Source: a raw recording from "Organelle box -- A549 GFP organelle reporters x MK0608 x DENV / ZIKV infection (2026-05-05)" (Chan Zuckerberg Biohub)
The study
Live A549 human lung adenocarcinoma cells carry one GFP organelle marker and one mCherry virus reporter, with or without dengue or Zika virus, in MK-0608 (an inhibitor of viral genome replication) or its solvent DMSO. Fields are imaged in 3D on a spinning-disk confocal.

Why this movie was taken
It is one of 16 fields of an uninfected well given 30 µM MK-0608, a no-virus control for the drug; uninfected DMSO fields (well D2) are the vehicle comparison. Top left: GFP-tagged G3BP1, a stress granule marker. Top right: label-free phase, one plane. Bottom left: mCherry pAL40, a DENV infection sensor; from general knowledge, such sensors are anchored in the endoplasmic reticulum and enter the nucleus once cut by the viral protease. Bottom right: merge, GFP green, mCherry magenta. Four frames, at 0, 6, 12 and 18 h after the first; 0.353 µm per pixel. The time of drug addition is not given. GFP is a maximum projection that may miss part of the cell depth; gamma is 0.7 and bright parts can saturate. There is no bleaching, drift or focus correction, and events between frames are unseen. Fields may overlap.

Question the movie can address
Without virus but with MK-0608, how are G3BP1 and the sensor distributed, and do they, or cell number and shape, change over 18 h?

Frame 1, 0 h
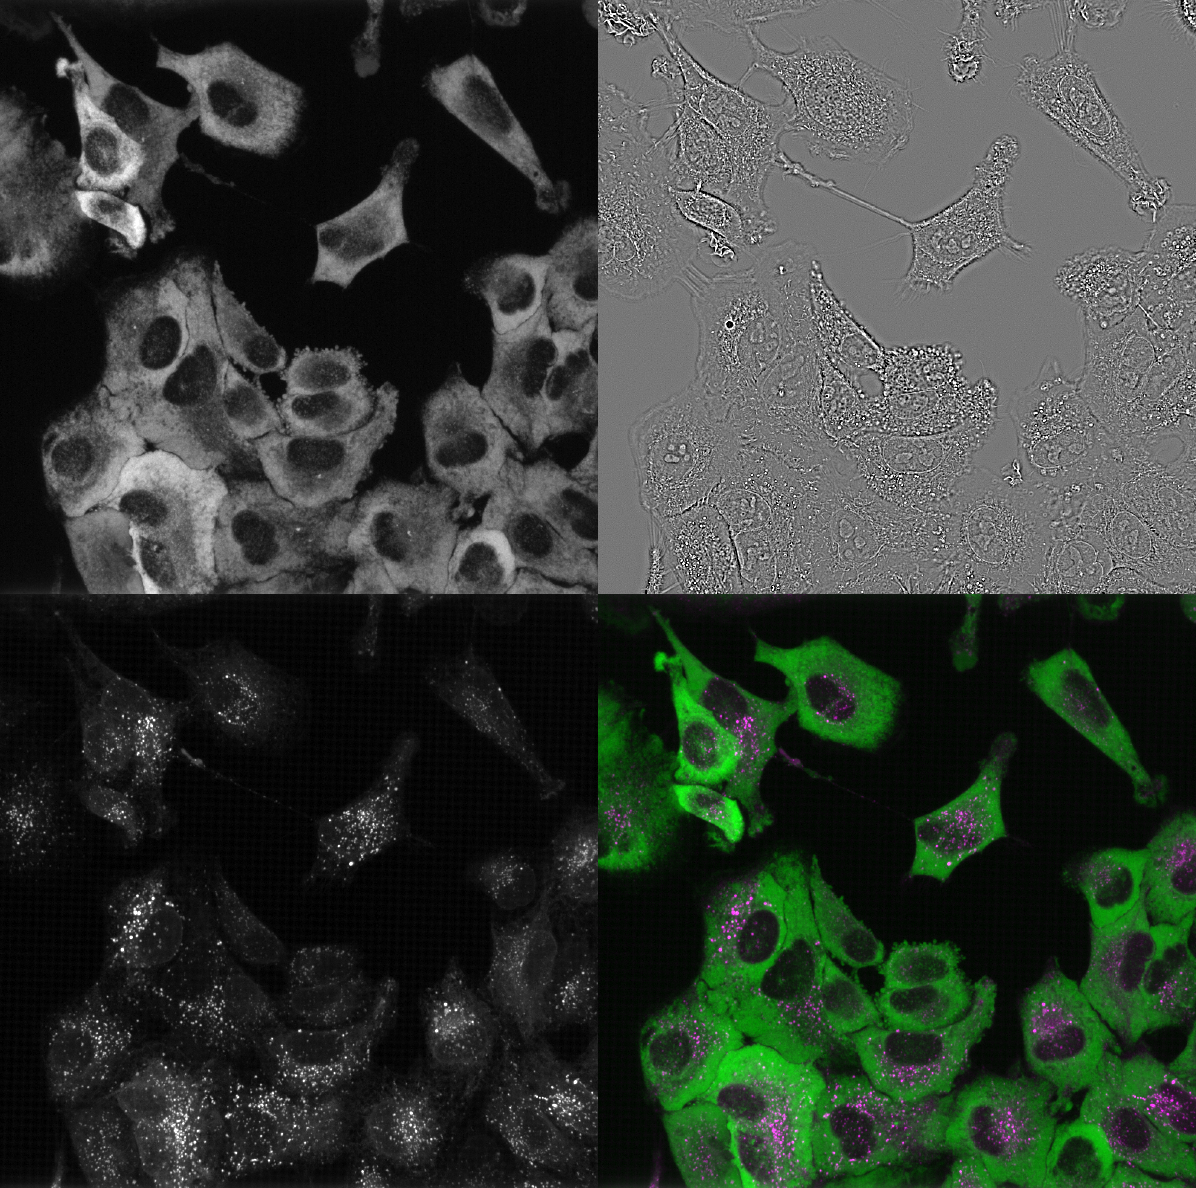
These A549 lung carcinoma cells are unstressed by the G3BP1 readout: the protein is spread through the cytoplasm and largely kept out of the nuclei, with no field-wide assembly of granules. G3BP1 is an RNA-binding protein. In other work, mRNA released from polysomes under stress drives it to condense into stress granules (PMC10824102). The few tiny specks here are too sparse to call that response, and vehicle-treated cells show similar ones. Brightness differs between cells, probably through differences in expression and thickness.

The sensor shows no sign of cleavage, as expected without viral protease: nuclei are usually dimmer in mCherry than the cytoplasm around them, as in DMSO cells. A faint, partly reticular haze that outlines some nuclei fits its expected ER anchorage. The rest sits in puncta, often crowded beside the nuclei. These are probably lysosomes, where mCherry keeps its fluorescence (PMC3931630), though ER-derived aggregates are possible; no organelle marker decides this.

The cells form a cohesive epithelial patch, with spread or elongated cells at its margins and in open space. A puncta-rich cell in the gap keeps a straight process about 50 µm long that reaches a neighbour and swells there. It could be a retraction fibre left by migration, a bridge left by division or a tunnelling nanotube. Some nuclei are already indented and one bright cell already holds two.

MK-0608, a nucleoside analogue, targets the viral polymerase (PMC4862633), which is absent here. The experiment therefore asks whether the drug alone provokes granules, relocates the sensor, or impairs growth and shape.

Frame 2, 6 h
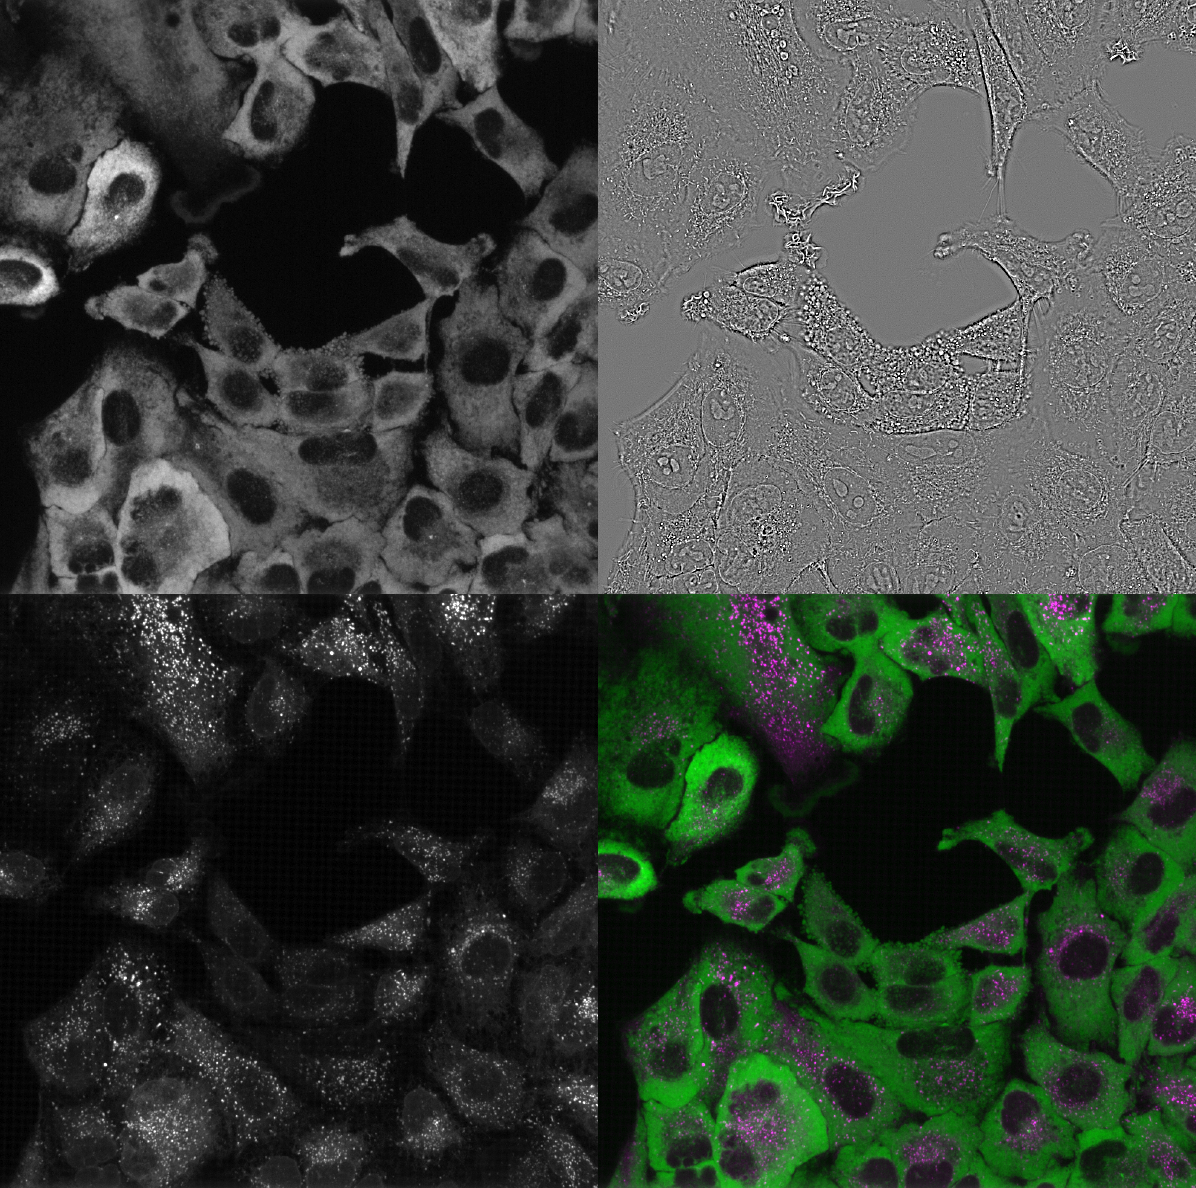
The cells remain motile and unstressed by the G3BP1 readout, and at least one has probably divided. G3BP1 is still diffuse and mostly excluded from nuclei, so the crowding brings no widespread granule assembly.

Cells have moved into the upper part of the field, narrowing the open space from roughly 40% to 23% of the area, and more nuclei are now in view. Beside the bright binucleate cell, the single cell seen at 0 h has been replaced by two small cells that share a straight border, with lobed nuclei pressed against it and sensor puncta at their far sides. This mirror symmetry makes them probable daughters, although mitosis itself fell between frames. Small paired cells beside the gap could be daughters too, so both division and immigration probably add nuclei. A large flat cell at the upper left probably advances by a ruffling lamella, since folded membrane with faint G3BP1 lies beyond its dim, thin front. The once-isolated cell cannot be matched securely.

The four-cell cluster with knobbly, bleb-like edges keeps its place and its intact nuclei, arguing against its surface projections being apoptotic blebs.

The sensor stays in cytoplasmic puncta and haze, with no new nuclear filling. The especially puncta-rich cells at the top are probably arrivals, so they do not show that the original cells accumulated more.

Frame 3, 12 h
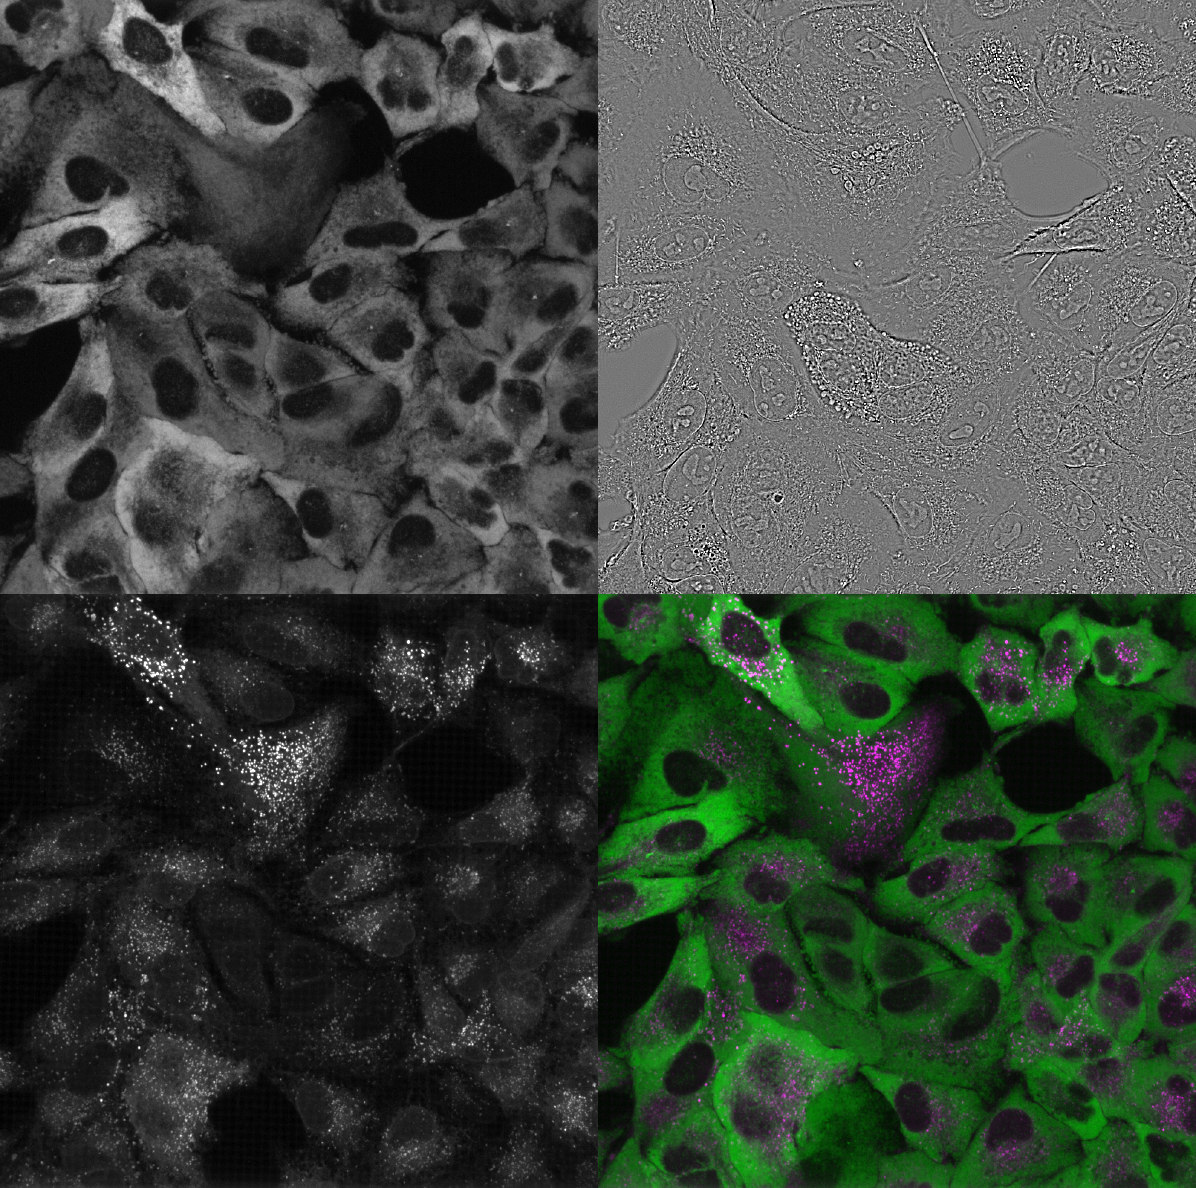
The cells have nearly closed the large gap by spreading and migrating into it, leaving about 6% of the field open. The puncta-rich flat cell from the upper left has probably pushed into the space with a broad, thin lamella, its G3BP1 dim where little cytoplasm lies in depth, while neighbours close in from the other sides. No nucleus can be assigned to this lamella, so its cell body is probably hidden or out of view. More nuclei are packed in, especially at the right. Small adjacent cells there could be daughters, but immigration remains an alternative.

The knobbly-edged cluster survives with four intact nuclei. Neighbours now surround it, and its projections persist mainly along the borders, further weakening the apoptosis reading. Its members still carry few sensor puncta, so they are probably clonal relatives with low expression.

G3BP1 stays diffuse and nucleus-excluded despite crowding and movement, with only sparse specks. The sensor fills no nucleus, but its bright puncta are sparser per cell area than at 0 h, by nearly 40%, and this decline also occurs in DMSO cells. A cell with G3BP1 but almost no mCherry now occupies the lower edge. Sensor-dark cells lay just below this field from 0 h, so it probably migrated in rather than losing its sensor. Several nuclei look indented or lobed, as some already did at 0 h and as many do in DMSO, so the shape alone is no sign of MK-0608.

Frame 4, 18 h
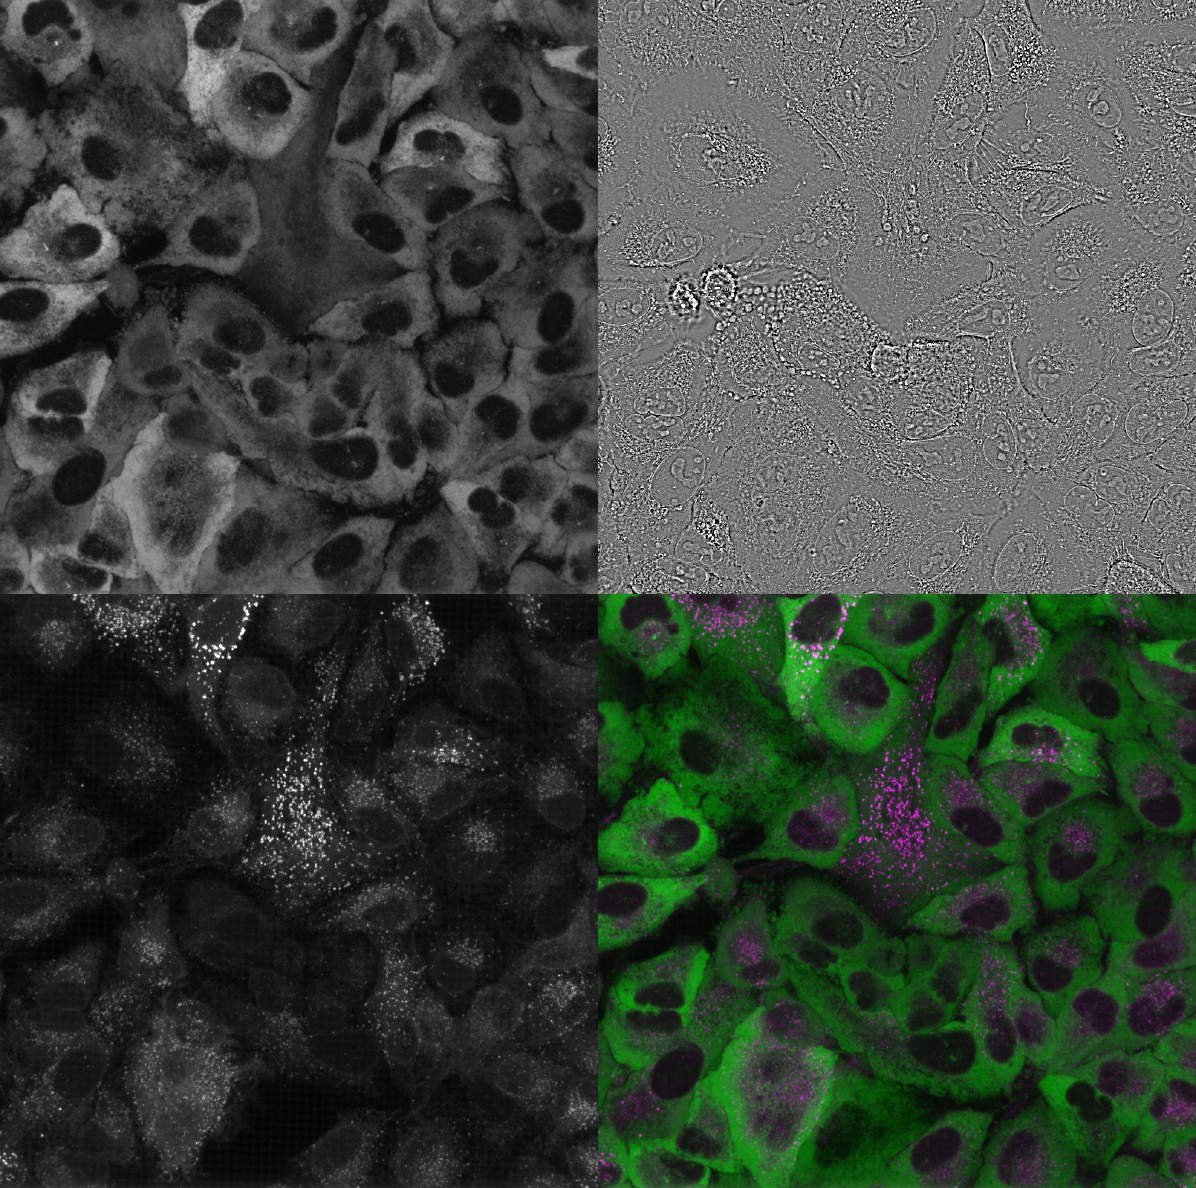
The cells have sealed the openings seen at 12 h and now form an almost continuous sheet. As neighbours close in, the puncta-rich flat cell is drawn into a narrow neck with a fan-shaped foot, its lamella pinched between them.

A spread cell at the left, which held one nucleus at 12 h, now has two flattened nuclei face to face with sensor puncta at the far sides. Its nucleus has probably divided; whether cytokinesis was completed is unclear.

The knobbly cluster has gone from four nuclei to a larger group of smaller ones, still sensor-poor, so its cells have probably divided too. Within it, two domed cells about 13 µm across sit side by side. Their G3BP1 spreads almost throughout, leaving a small dark centre like that of dividing cells elsewhere in this well, so they may be daughters finishing division. Vesicles line the cluster's edge, and two refractile round bodies about 11–13 µm wide lie beside it, one with faint G3BP1. These could be dying or shed cells, so local death cannot be excluded.

G3BP1 stays diffuse, with only isolated specks, and the sensor fills no nucleus. Its puncta often nestle in nuclear indentations, where the centrosome usually gathers lysosomes, which fits but does not prove that identity. They are finer and dimmer than at 0 h: bright puncta per cell area have fallen by more than half, while the haze is nearly unchanged. DMSO fields show the same trend, so culture or imaging is more likely than MK-0608 to explain it.

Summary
These A549 cells carry two standing readouts. G3BP1 condenses when stress leaves untranslated mRNA exposed, and the sensor should release mCherry into nuclei only when viral protease cuts it. Neither response appears. At 0 h, the cells form a patch with open space beside it, G3BP1 is diffuse and largely nucleus-excluded, and the sensor sits in cytoplasmic puncta and a faint ER-like haze. By 6 h, cells have moved into the upper field, and one cell has been replaced by a mirror-image pair, a probable division. By 12 h, a broad lamella and advancing neighbours have almost closed the main gap, and by 18 h the cells form a nearly continuous sheet. Open space falls from about 40% to under 2%, and visible nuclei rise from roughly 28 to about 50. Immigration, division and nuclear lobing could all add profiles; a one-nucleus cell at 12 h has two facing nuclei at 18 h. The knobbly cluster gains smaller nuclei, probably by division, though refractile bodies beside it leave local death or shedding possible. The sensor's puncta become sparser and dimmer throughout, without nuclear filling.

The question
The movie answers this largely, and the control fields help. All four frames show G3BP1 diffuse in the cytoplasm, with only sparse specks, and the sensor without nuclear filling, although granules that formed and dissolved between frames would be missed. The sensor does change quietly: bright puncta per cell area fall by more than half and the punctate share of its signal from about 22% to 12%, while the haze holds steady. The same trend in three DMSO fields argues against a drug effect; dilution by growth, slower turnover than bleaching, or focus could explain it. Cell number and shape change: isolated or elongated cells give way to a packed sheet. DMSO cells close their gaps over the same time, with a similar, roughly two-fold rise in detectable nuclei. These cells can therefore still migrate, spread and probably divide in the drug, and metaphase-like and late-division cells appear in an overlapping field of the same well. No gross effect of MK-0608 is seen, but one well per condition, overlapping fields and the unknown time of drug addition leave modest effects open.

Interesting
1. A cell near the bottom at 12 and 18 h has G3BP1 but almost no mCherry, whether puncta or haze. Its neighbour is punctate, so the puncta probably report sensor protein rather than general autofluorescence. Sensor-dark cells lay just below this field from 0 h and also occur in DMSO, so this is probably a stable non-expressing subset that moved in. I am moderately confident. Imaging parental cells without the sensor, then adding LysoTracker or LAMP1 and an ER marker, would test the puncta's origin and location.

2. Many nuclei are indented or lobed, and some cells hold several. Both features are present at 0 h and in DMSO, and a crude outline measure shows no clear rise over time. Mitotic errors, polyploidy or a centrosome pressing on the nucleus are likelier than a drug effect. The two probable daughters at 6 h have lobed nuclei, which suggests that some shapes arise as nuclei re-form. DNA and lamin staining, frequent imaging and blinded scoring against DMSO would separate these.

3. The knobbly, sensor-poor cluster keeps its surface texture from 0 to 18 h while its nuclei multiply. Similar knobbly cells occur in DMSO, so the drug is not needed. It may be a related clone with unusual membrane protrusions, or cells shedding vesicles. Confidence is low. Membrane labelling, lineage tracking and a live caspase reporter would help.

